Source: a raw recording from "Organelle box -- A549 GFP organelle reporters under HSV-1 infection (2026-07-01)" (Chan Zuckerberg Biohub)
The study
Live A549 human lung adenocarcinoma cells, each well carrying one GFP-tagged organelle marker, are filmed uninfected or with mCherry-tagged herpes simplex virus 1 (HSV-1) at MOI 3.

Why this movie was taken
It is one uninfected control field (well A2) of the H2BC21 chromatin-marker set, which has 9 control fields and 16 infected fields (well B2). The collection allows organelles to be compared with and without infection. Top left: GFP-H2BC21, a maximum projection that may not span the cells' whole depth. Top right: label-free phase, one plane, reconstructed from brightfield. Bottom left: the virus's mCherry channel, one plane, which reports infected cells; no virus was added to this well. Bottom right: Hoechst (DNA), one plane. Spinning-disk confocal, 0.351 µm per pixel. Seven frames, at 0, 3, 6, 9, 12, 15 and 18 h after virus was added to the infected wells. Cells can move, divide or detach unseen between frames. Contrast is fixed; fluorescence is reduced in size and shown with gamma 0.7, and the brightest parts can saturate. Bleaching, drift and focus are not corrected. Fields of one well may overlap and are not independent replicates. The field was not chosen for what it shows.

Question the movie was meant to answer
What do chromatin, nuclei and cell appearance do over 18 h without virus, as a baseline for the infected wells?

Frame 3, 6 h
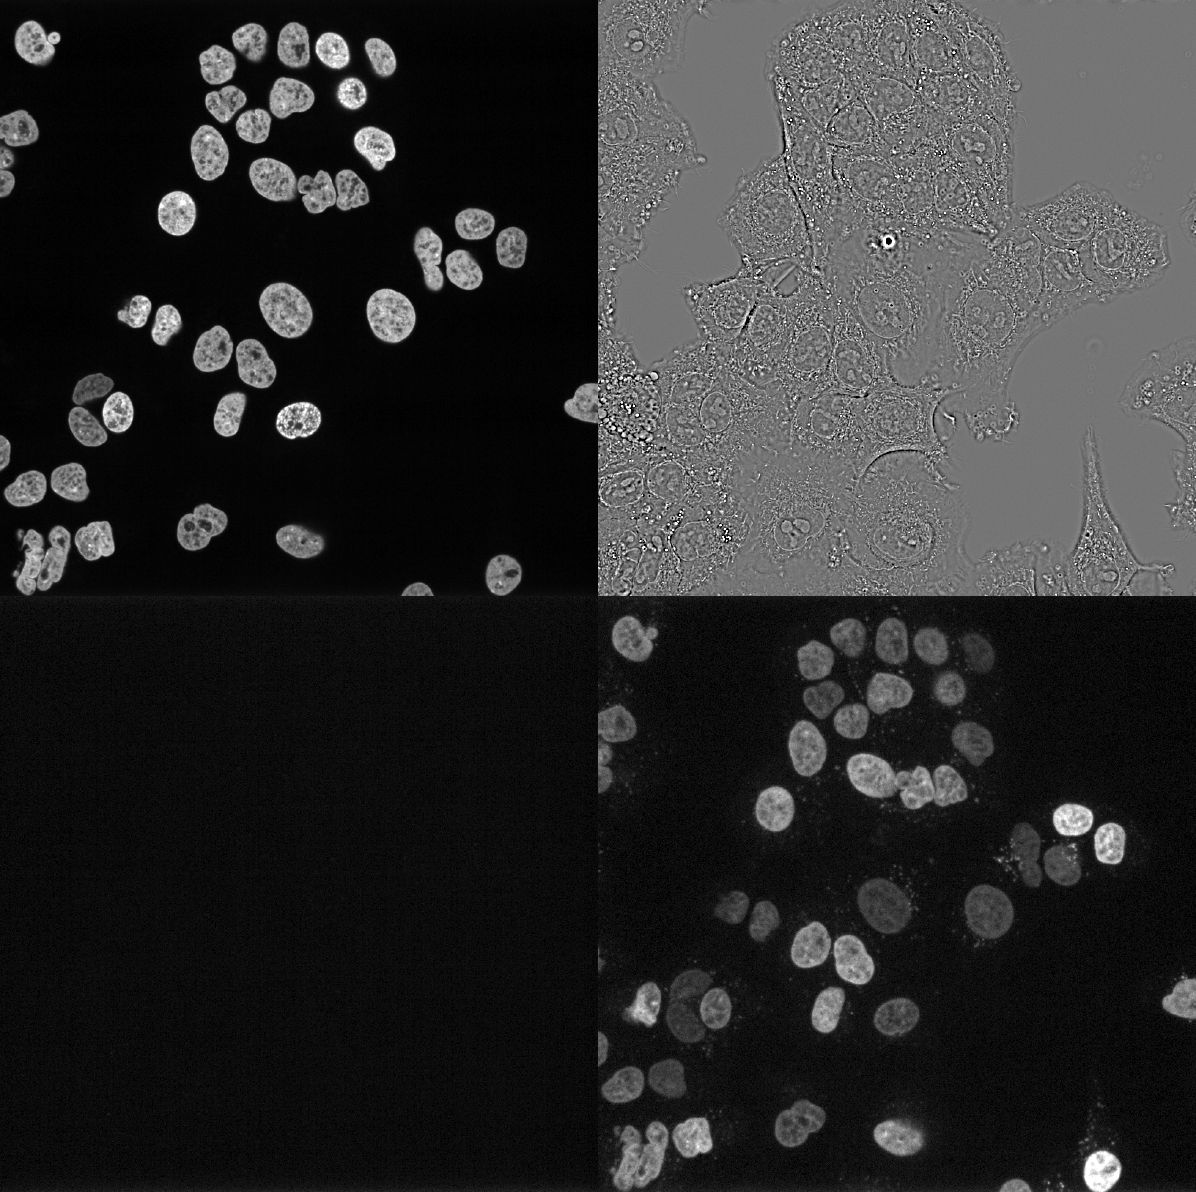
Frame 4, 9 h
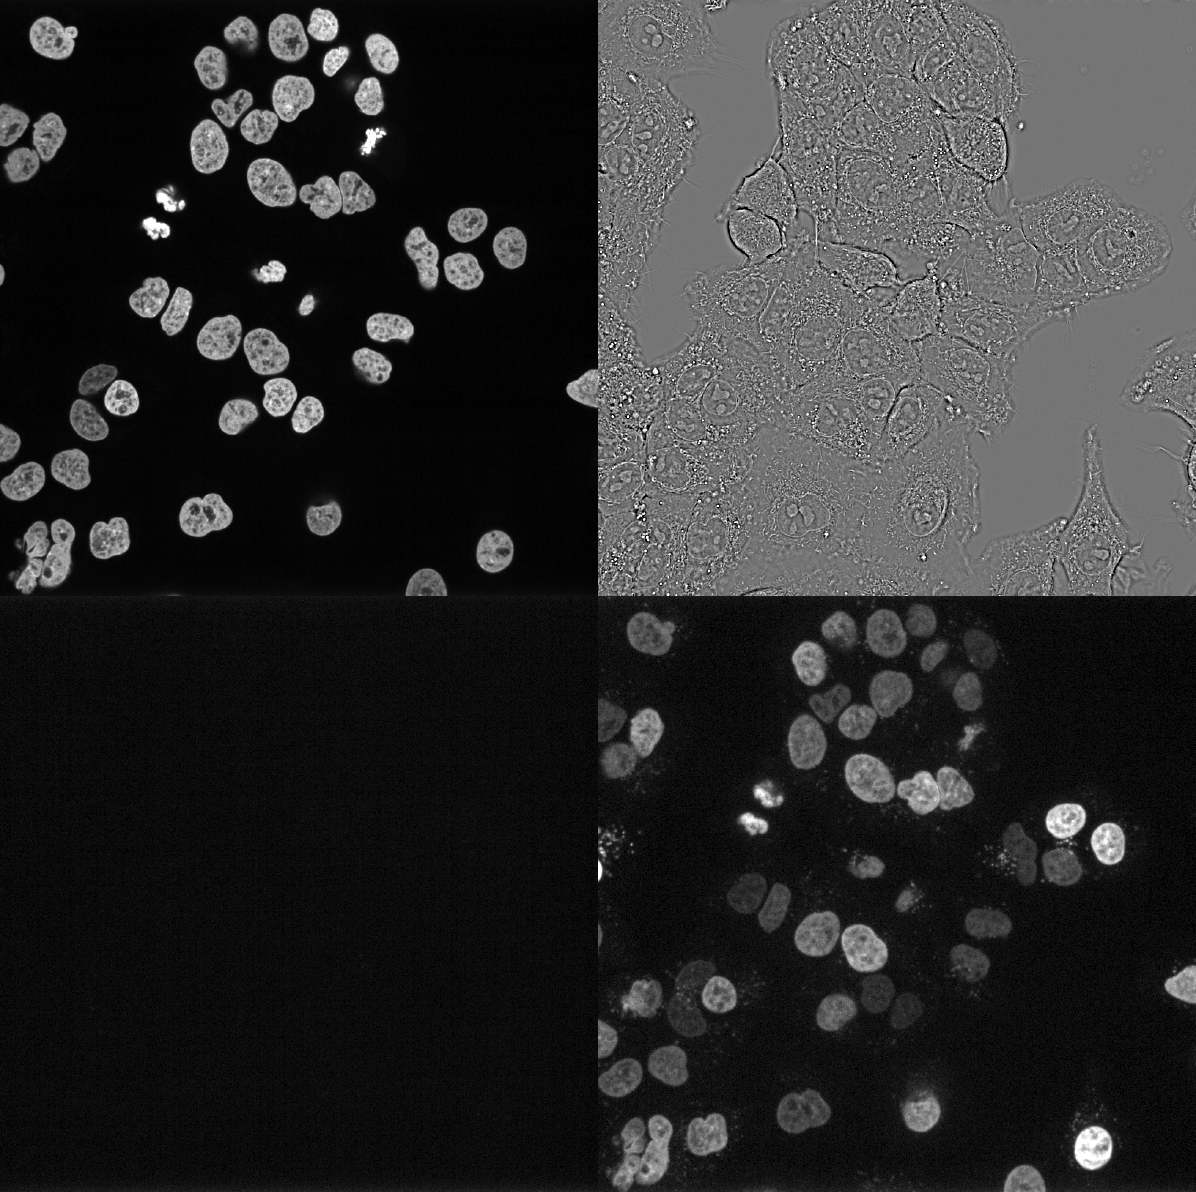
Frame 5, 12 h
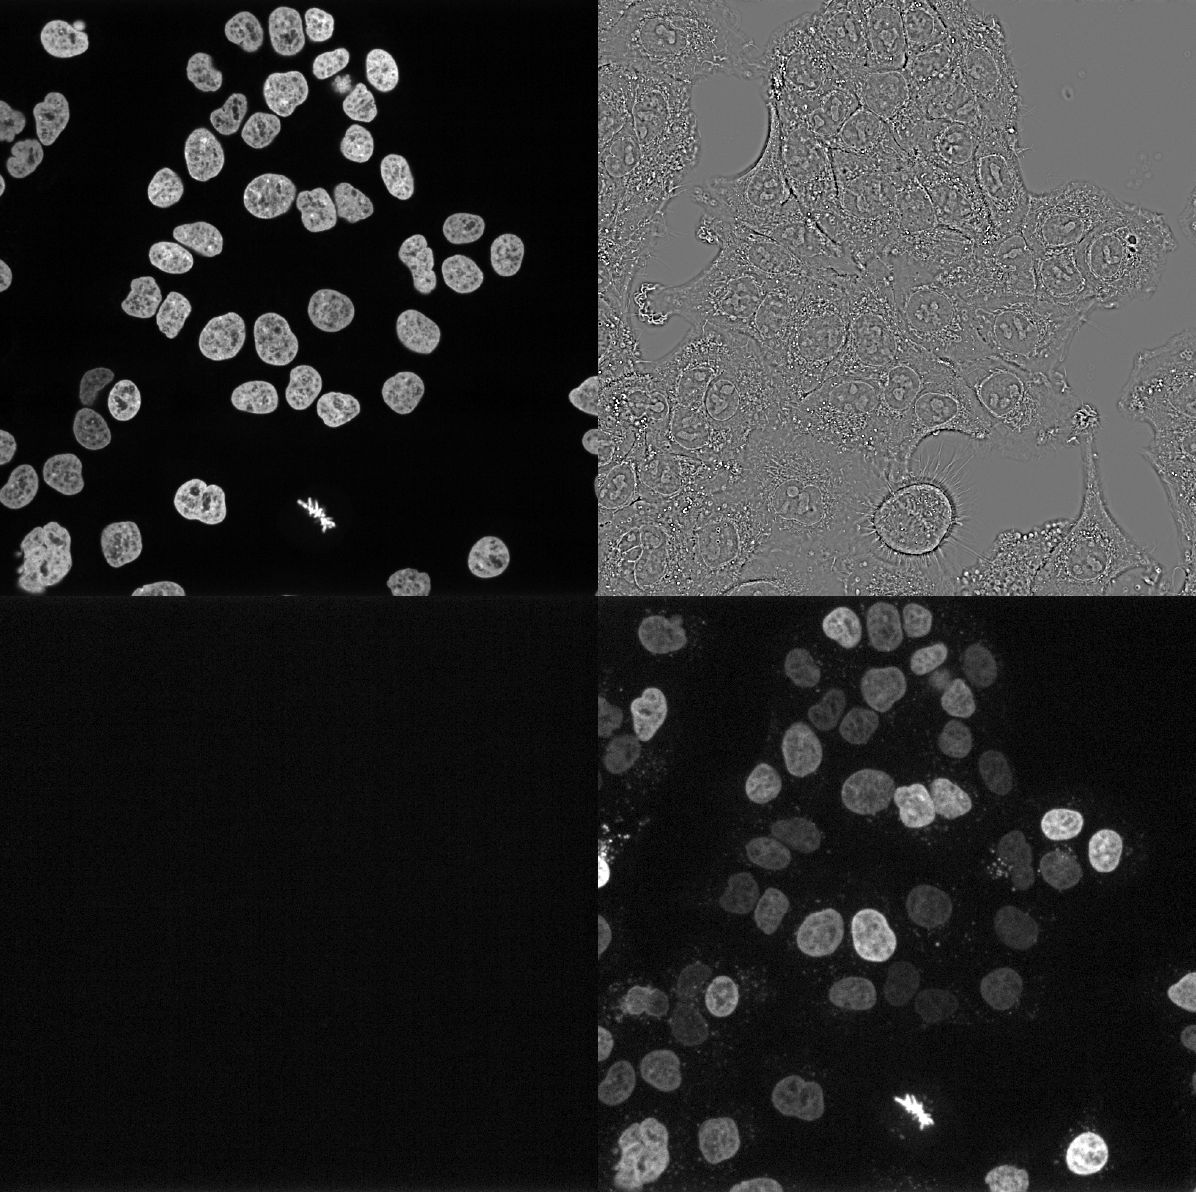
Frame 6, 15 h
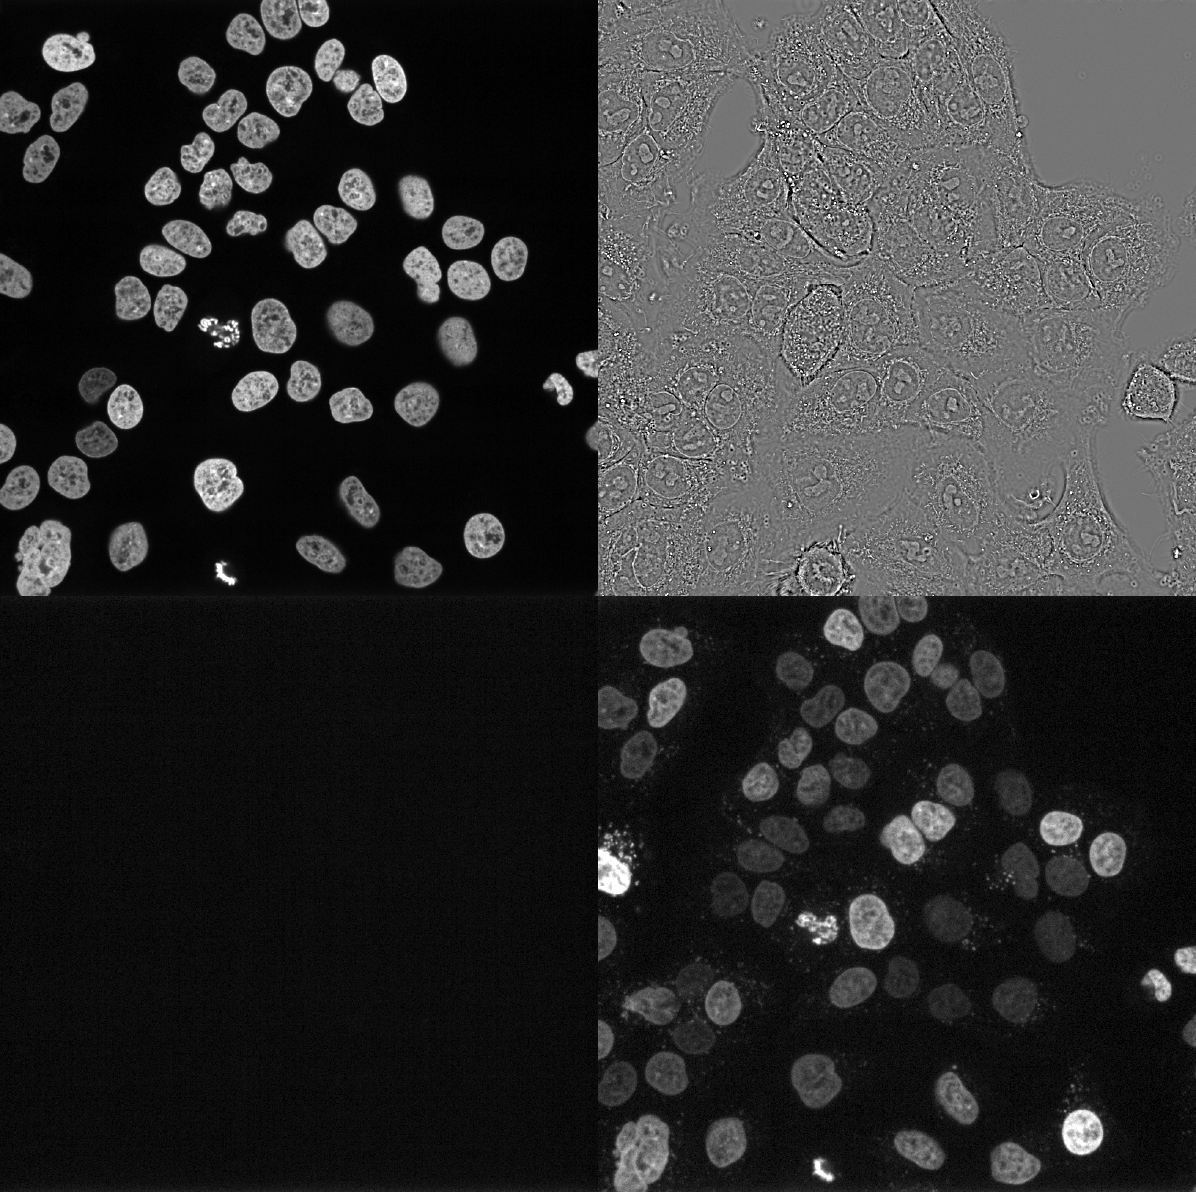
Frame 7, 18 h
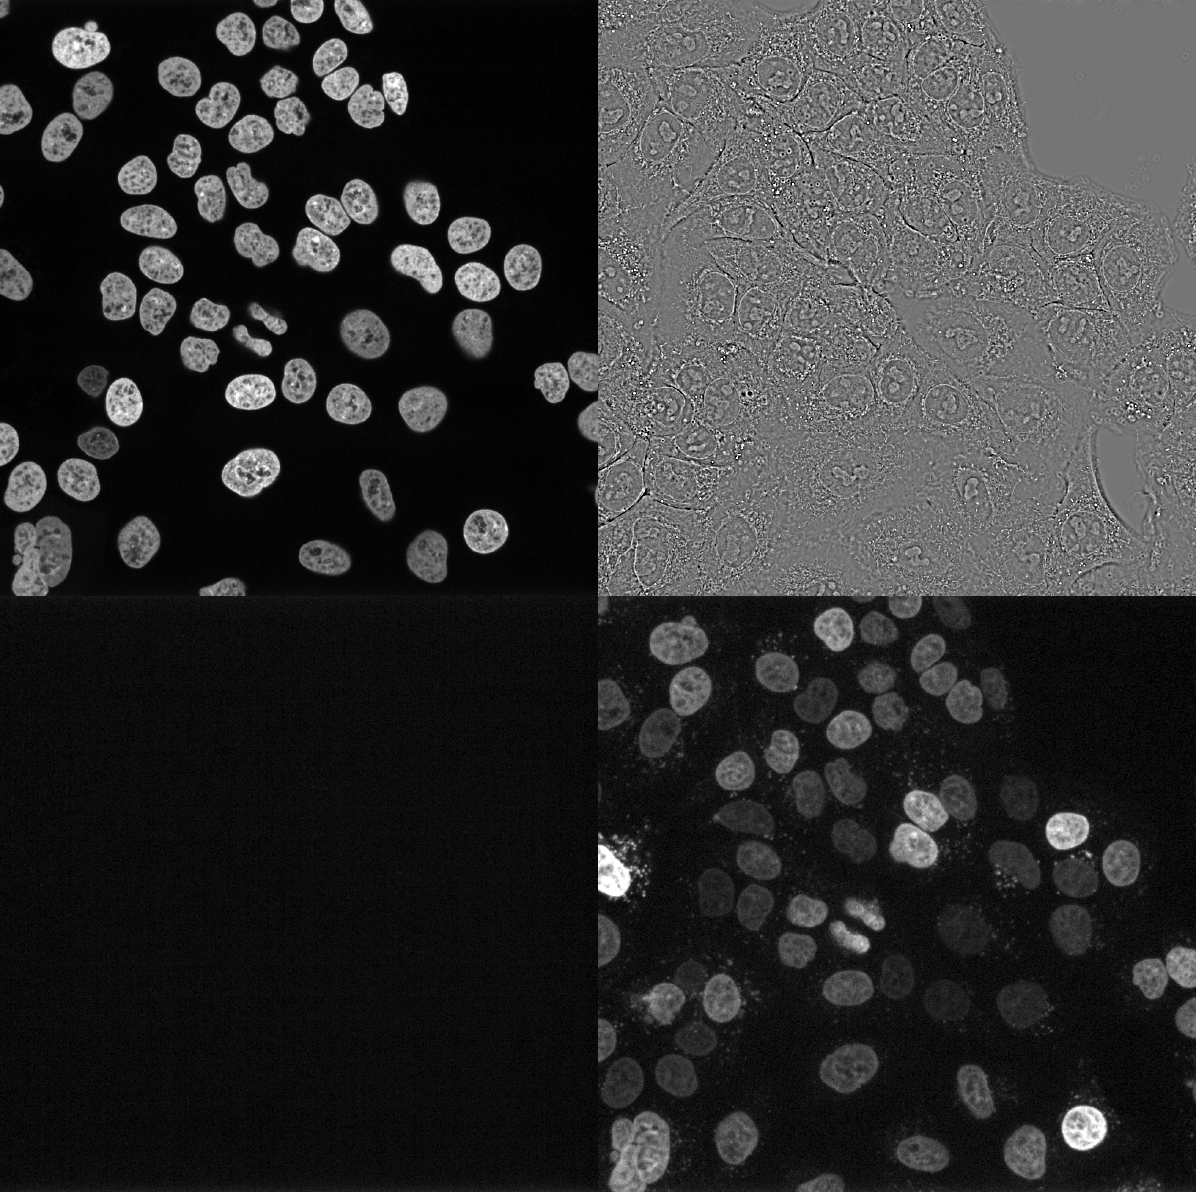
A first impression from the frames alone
One interphase nucleus loses about half its H2B within 3 h while keeping its Hoechst. Seen: at 12 and 15 h the mass is evenly H2B-bright. At 18 h its right-hand part is clearly dimmer and its lobed left-hand neighbour stays bright. The notes record nearly unchanged Hoechst and a faint cytoplasmic GFP haze too weak to hold the loss. Known: nucleosomal H2B exchanges slowly, so bleaching or dilution should not remove half of it in one nucleus and spare the one touching it. Inference: the envelope may have ruptured and released a mobile H2B pool, the histone may have been degraded, the cell may be dying early, or an overlapping nucleus may have slid away and exposed a dimmer one. The overlap reading is serious because this is a maximum projection of crowded nuclei.

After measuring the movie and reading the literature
One nucleus loses half its histone signal
In one uninfected lung cancer cell, one nucleus lost about half of its fluorescent histone H2B signal, evenly, within three hours while its DNA stain barely changed and a faint green haze appeared around it; this was seen once, and its cause is unknown.

What cannot be tested comes first. This is one nucleus, in the last interval of the film, with no envelope, death or untagged-H2B marker and no raw z-planes. The loss of signal is seen; its cause is not.

The broad right-hand nucleus of a lobed mass falls from 478 to 237 in linearised H2B between 15 and 18 h, while Hoechst goes from 337 to 313 and area is unchanged. Nearby nuclei change by x0.90 to x1.34, which excludes bleaching and lamp drift. The touching lobes also lose 22%, so they are not spared as the first reader implied.

The serious artefact was an overlapping nucleus hidden by the maximum projection. I aligned 18 h to 15 h using Hoechst only and applied that warp to GFP. The GFP textures then agree at 0.80, as in other nuclei (0.68, 0.80), against 0.33 for a misplaced control. The same nucleus was therefore the bright one at 15 h. Projection could still bias the size of the loss and the haze, but is unlikely to have produced the event. Averaging played no part.

The loss is strikingly even: the aligned ratio is 0.47 to 0.58 across the middle 80% of the nucleus. Loss of only a loose pool should be uneven, so bound signal went too. Evenness equally fits tag cleavage, proteolysis or quenching.

A faint GFP haze with a cell-shaped edge appears at the same step. It is the brightest of 1,358 perinuclear rings in four control fields, although it was already raised at 15 h. It is about as bright as the haze of mitotic cells, so I infer that nuclear containment failed. The haze holds only about 2% of the loss in a rough estimate, and mitotic chromosomes stay bright beside similar haze. Haze on both sides suggests a shared cytoplasm, unproven.

It does not repeat. Of 17 drops below x0.67 in 820 links, four kept their Hoechst: this one, a prophase, a telophase pair and a GFP-negative nucleus. Infected fields show many drops, but those viewed had mCherry and hollow nuclei.

The record has no paper. The nearest paper opened, PMC4962089, finds H2B-GFP constant during spontaneous ruptures. A uniform halving in a whole interphase nucleus is what remains unreported in ten searches. The archive's z-stack would settle total H2B; short-interval imaging with an NLS reporter, a death dye and an untagged-H2B antibody would separate rupture, death and tag loss.

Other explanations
- Overlapping nucleus slid away: 0.04. The GFP texture at 15 h is that of the same nucleus at 18 h (0.80 aligned against 0.33 misplaced). Raw planes would be decisive and were not available.
- Early cell death with permeabilisation or proteolysis: about 0.3, compatible with the main reading. For: leak and loss in an abnormal lobed nucleus. Against: no Hoechst condensation, no rounding. There is no later frame, so it cannot be excluded.
- Tag cleavage or GFP quenching: 0.25, raised because the loss is uniform. Against pH quenching: cytoplasmic GFP rose and the touching lobes fell only 22%, although the lobes sharing that cytoplasm is inferred. Cleavage cannot be excluded.
- Focus or axial clipping: 0.04. Texture is sharp; defocused nuclei look blurred and lose Hoechst.
- Bleaching or display: under 0.02; neighbours rise or hold.
- Swelling: 0.03; area x1.01, Hoechst x0.93.
- HSV-1 infection: 0.02; no virus added, no mCherry, no hollow nucleus.
- Prophase: excluded by morphology.

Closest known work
Nearest, opened (passages): PMC4962089, spontaneous nuclear ruptures filmed with H2B-GFP and mCherry-NLS. Same: live interphase nuclei with H2B-GFP. Differs: there H2B-GFP stays constant or rises locally; here it halves. What is left as new: a uniform halving in a whole, otherwise intact-looking interphase nucleus.
- PMC13750403 (opened): H2B lower in nuclear blebs (0.58 of body). Differs: static ratio in a bleb, with DNA lower too.
- PMC10322720 (opened): histone-mark changes in ruptured micronuclei. Differs: modifications, micronuclei.
- PMC7502055 (opened): H2B-GFP micronuclei over days; degradation rare or never. Differs: micronuclei.
- PMC8498869 (opened): H3 puncta in cytoplasm after H3K9me3 loss. Differs: H3, puncta, induced.
- PMC9894866, PMC8080619 (opened): micronucleus rupture; nothing matching in the passages read.
- PMC3795045 (abstract): core histones mobilised by HSV-1. Differs: infection.
- PMC11171664 (abstract): PA200-proteasome degradation of core histones. A candidate mechanism.

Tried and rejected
- Search for a second case in four control fields: the best candidate, A_2_5 at 0-3 h, was a mislink to an already dim nucleus.
- Haze search: other patches over 250 px were mostly mitotic cells, plus defocused nuclei or debris, edge glow and one granular cell.
- Integrating released against lost H2B: only a weak bound is possible.
- Overlap, by Hoechst-guided alignment with a misplaced control.
Measurements against the reading: left lobes also fall 22%; haze ring already raised at 15 h, 5.7; rigid texture correlation only 0.40-0.44; loss uniform, which also fits tag loss or quenching; haze far too weak to hold the loss.

